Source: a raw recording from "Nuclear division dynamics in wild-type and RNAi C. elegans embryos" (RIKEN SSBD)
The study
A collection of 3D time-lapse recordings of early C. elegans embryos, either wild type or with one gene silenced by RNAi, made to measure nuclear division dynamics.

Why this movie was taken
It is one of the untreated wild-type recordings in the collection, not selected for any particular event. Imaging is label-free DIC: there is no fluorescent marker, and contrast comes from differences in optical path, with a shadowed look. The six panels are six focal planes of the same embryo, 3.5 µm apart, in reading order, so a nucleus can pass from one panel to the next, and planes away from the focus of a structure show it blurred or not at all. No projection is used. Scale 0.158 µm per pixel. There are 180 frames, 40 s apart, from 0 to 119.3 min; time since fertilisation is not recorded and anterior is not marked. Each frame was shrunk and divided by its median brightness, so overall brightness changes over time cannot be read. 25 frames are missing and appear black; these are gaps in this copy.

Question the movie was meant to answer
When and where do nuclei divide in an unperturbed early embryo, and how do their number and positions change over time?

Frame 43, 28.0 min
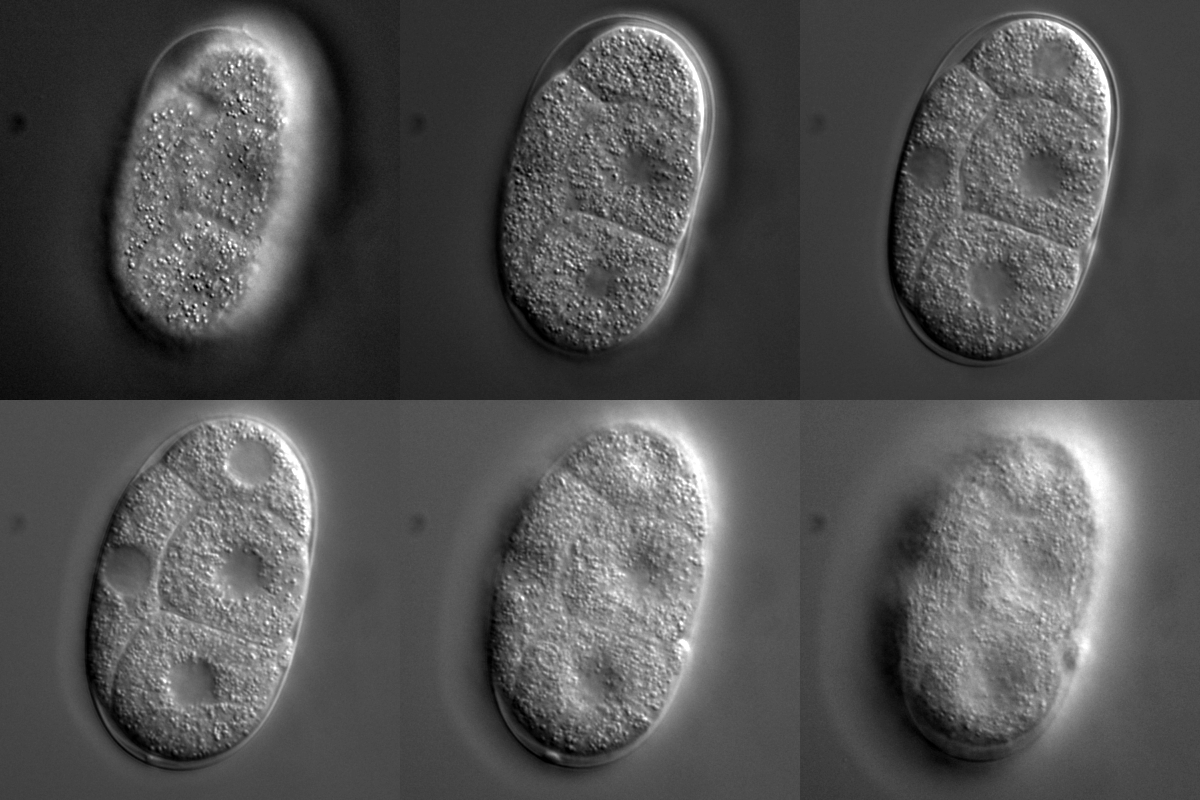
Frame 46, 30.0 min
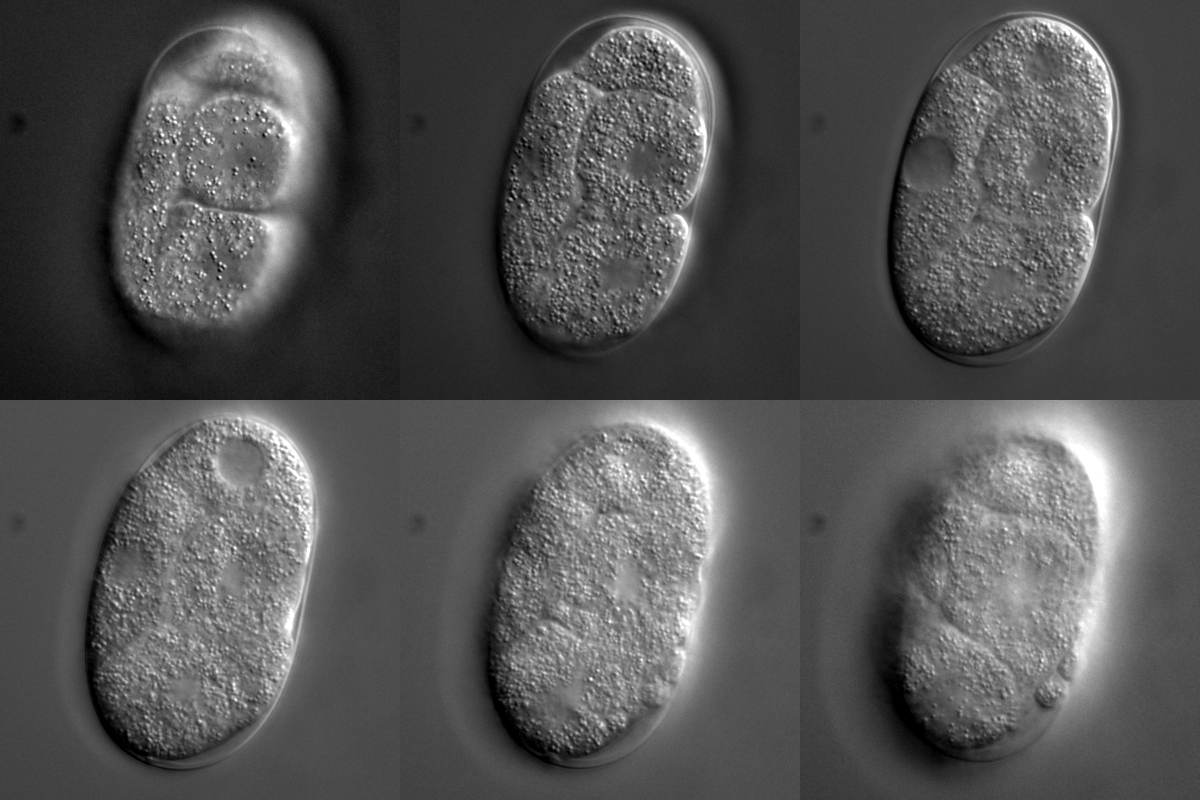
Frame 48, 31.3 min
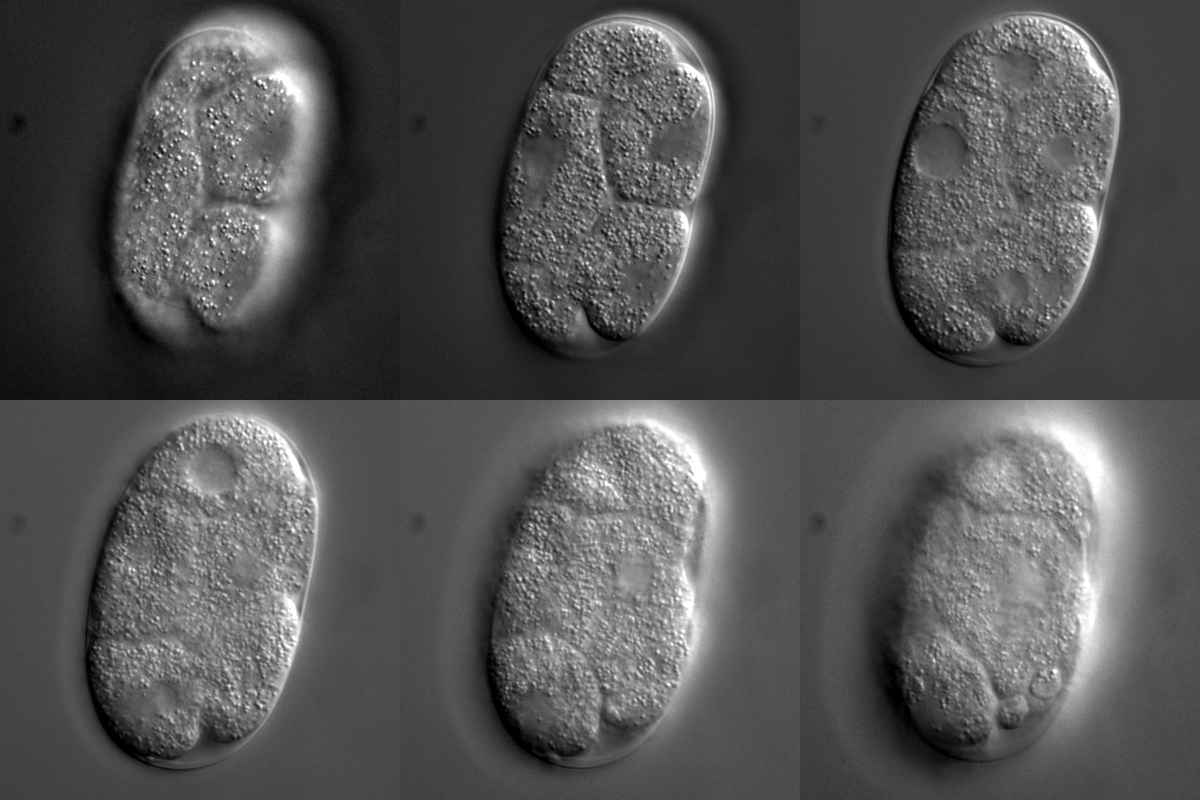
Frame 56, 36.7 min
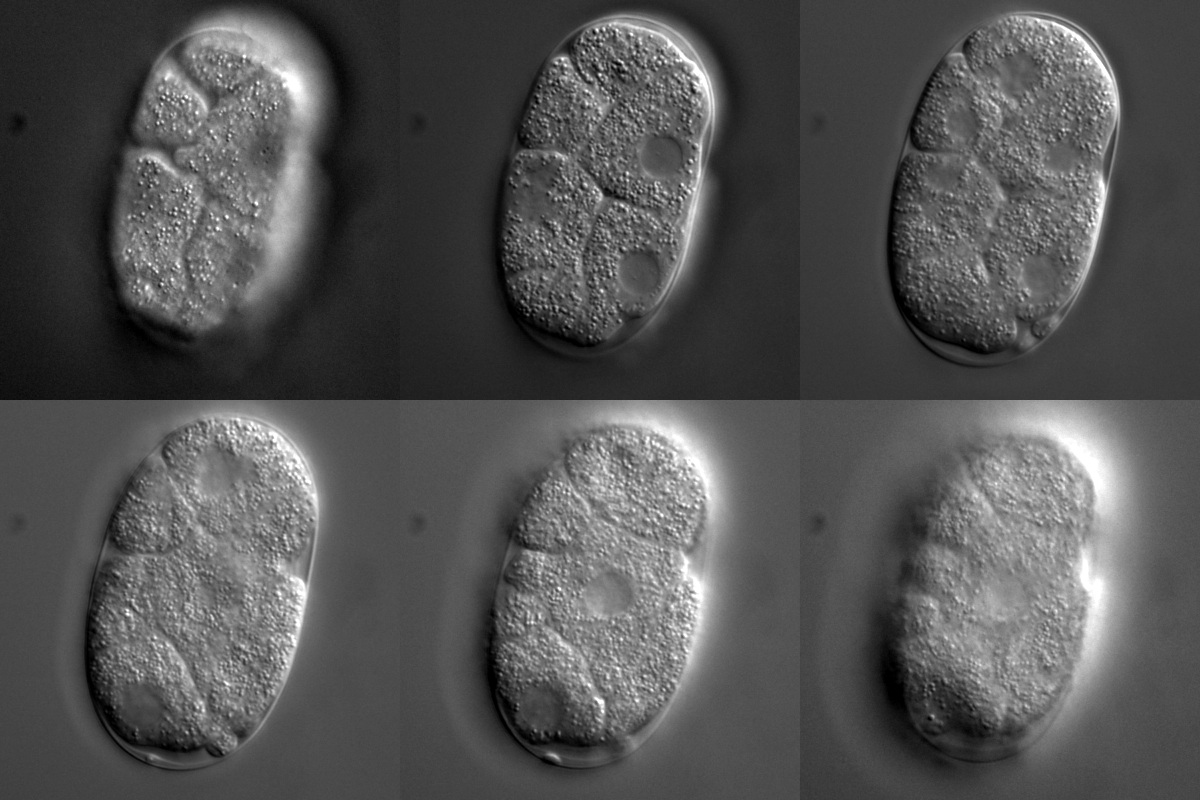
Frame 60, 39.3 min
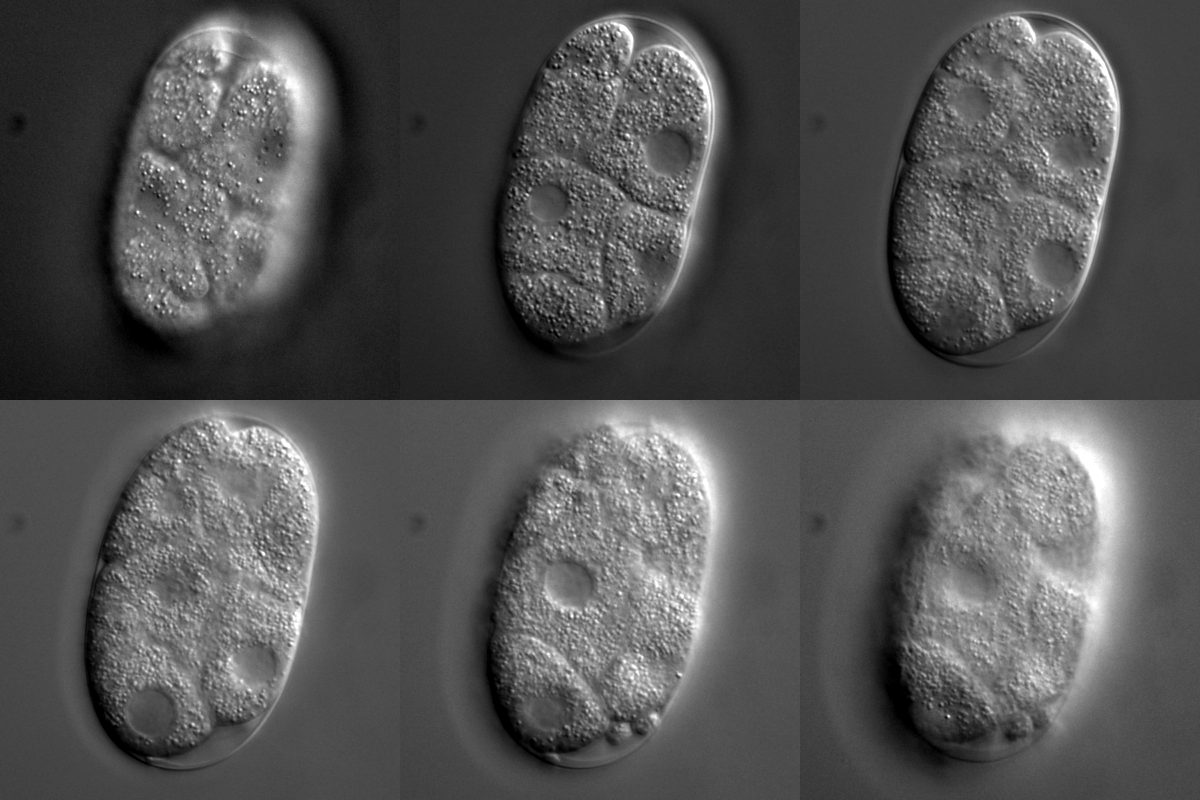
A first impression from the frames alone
AB, MS and C cycles lengthen at about the same clock time, so the AB jump may not be AB-specific. The notes treat the AB step (about 17 to 25 min) alone. The other notes' nuclear-loss times give EMS to MS about 18 min, MS to its daughters about 21 and then about 22-24. P2 to C takes about 19 min and C to its daughters about 24. Ordered by starting time, cycles beginning before about 45 min last roughly 16-19 min, and those beginning after about 50-60 min last roughly 21-27 min, in all three lineages. In C. elegans, smaller cells generally cycle more slowly. Inference: a change shared by the whole embryo (zygotic transcription, depletion of a maternal factor, even a stage temperature drift) could add to the volume effect. A pure volume rule should order cycles by cell size rather than by clock time. MS and C pairings after about 56 min are partly inferred.

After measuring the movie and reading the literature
Later worm embryo divisions slow in several lineages
In one normal worm embryo the later cell cycles take longer in three cell families, but cell size falls almost exactly as time passes, so this movie cannot separate a shared clock from the already published link between smaller cells and slower cycles, and one germline cell that cycles slowly early speaks against a clock shared by every cell.

The first reader noticed that cell cycles in the AB, MS and C families become longer in the second half of this wild-type recording, and asked whether one embryo-wide change lies behind it. The decisive test could not be run: it needs embryos in which size and time are separated, and measured rather than nominal cell volumes.

I re-timed nuclear loss from sheets of the focal planes. The basic numbers hold for this one embryo. AB cycles last 14.3, 13.7, 15.5, 17.0, 24.5 and 27 min. EMS, MS, MSx and MSxx last 14.7, 18.1, 20.8 and about 25.5 min. P2, C and C daughters last 18.9, 19.2 and about 24.5 min. The latest MS and C identities are inferred. No projection or averaging was involved, and the black frames cost only one or two frames per event.

A single clock for every cell does not fit. P2 and ABx begin 2.4 min apart but take 18.9 and 13.7 min. P3 begins at 36.6 min and takes 26 min, between AB cycles beginning at 29 and 44.5 min that take 15.5 and 17 min. This is one germline cell in one embryo, so a clock restricted to somatic cells remains possible. MS lengthens without a localised step, and C offers only one comparison.

The somatic version cannot be judged. Log volume and start time correlate at -0.98 overall and -0.99 within AB, MS and C. Over all 15 cycles volume plus a lineage offset fits best, but that advantage disappears when P3 is left out, and within AB, MS and C the clock is slightly ahead. Ea and Ep, at about 41 min, fit neither.

The AB16 cycle is 1.41-1.45 times the one before in all four wild-type movies, against about 1.21 expected from halving volume at the published exponent of 0.27. Reading error matters: only the main movie excludes 1.21 (range 1.22-1.71), and within it the AB ratio overlaps those of C, late MS and P3. I therefore cannot say that the step is confined to AB. Lineages other than AB were not traced in the three other movies.

The record gives no cycle lengths, and no source paper was available. Arata and colleagues (PMC4309120) already describe gradual lengthening in all founder lineages, with size dependence that differs by lineage. Jankele and colleagues (PMC7972452) changed relative cell size and found that P1 descendants sped up while AB descendants rarely responded. The lengthening is known. Its most natural reading is lineage-dependent scaling with size, though that cause is inferred here, not shown. What is left open is whether time adds to size.

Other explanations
1. A time-dependent change shared by somatic cells (transcription or maternal depletion) adding to volume (about 15%). For: in AB/MS/C the clock leads by 3.4 AICc units, and the AB16 ratio exceeds a volume rule. Against: MS lengthens without a localised step, and r = -0.99 makes the fit undecidable. P3, a germline cell, excludes a clock common to all cells but not a somatic one.
2. AB-specific change at the AB16 generation (about 15%, can coexist with the main explanation). For: the largest ratio, similar in 4 of 4 movies. Against: its range overlaps Cx/C, MSxx/MSx and P3/P2 in the main movie, and its excess over 1.21 is individually clear in only 1 of 4.
3. Stage temperature drift (under 5%). Against: the lengthening falls at the same AB generation in four recordings, including a slower one. Temperature was not recorded and mitosis length was not measured.
4. Misreading, black frames or plane sampling (under 10% for AB, MS and P3 differences of 7-10 min; larger for MSxx and Cx). No projection or averaging was used; gaps shift events by one or two frames.

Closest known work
PMC4309120 (Arata et al. 2015; opened), nearest. Same: wild-type DIC embryos, nuclear-loss timing of AB, MS, C, P, E, D (Fig 1A caption), intervals that 'increase gradually in all the founder cell lineages', cycle duration against volume by lineage (Fig 2), interphase but not mitosis lengthening (Fig 4). Differs: in the parts read, it does not test start time as a competing variable and does not comment on an AB16 step. Text and captions only.
PMC7972452 (Jankele et al. 2021; opened at passages). Equalising AB and P1 speeds P1 descendants, while AB cycle duration rarely correlates with AB size. It changes size experimentally; it also means a plain volume rule may not hold for AB.
PMC4501849 (Ho et al. 2015; opened at passages): lineage-wide cycle lengths and RNAi; different question.
PMC9641140 and PMC5571195: passages read, background only.
PMC10070942 and PMC7721714: found by search, not opened.
Left as new: only the untested question of whether time adds to size, and the size of the AB16 step.

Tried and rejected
- Nuclear radius as a volume proxy: fitted circles overshot several nuclei (EMS, P2, ABxx) and frames were at unequal cycle stages, so it was not used.
- Finer views of the replicates: the picture limit had been reached and nothing was shown.
- Perturbing volumes by 10% and durations by 0.8 min: clock coefficient -0.29 to +0.46 per hour, undetermined.
- Leaving out cells: removing P3 removes the advantage of volume; adding Ea/Ep worsens every model (RMS 17-20%), so neither size nor clock explains E.
- 'Only AB shows a step', written in my first draft, was withdrawn: ratio ranges overlap.
- RNAi movies were not opened; none is a clean transcription block or size change (inference from gene names).

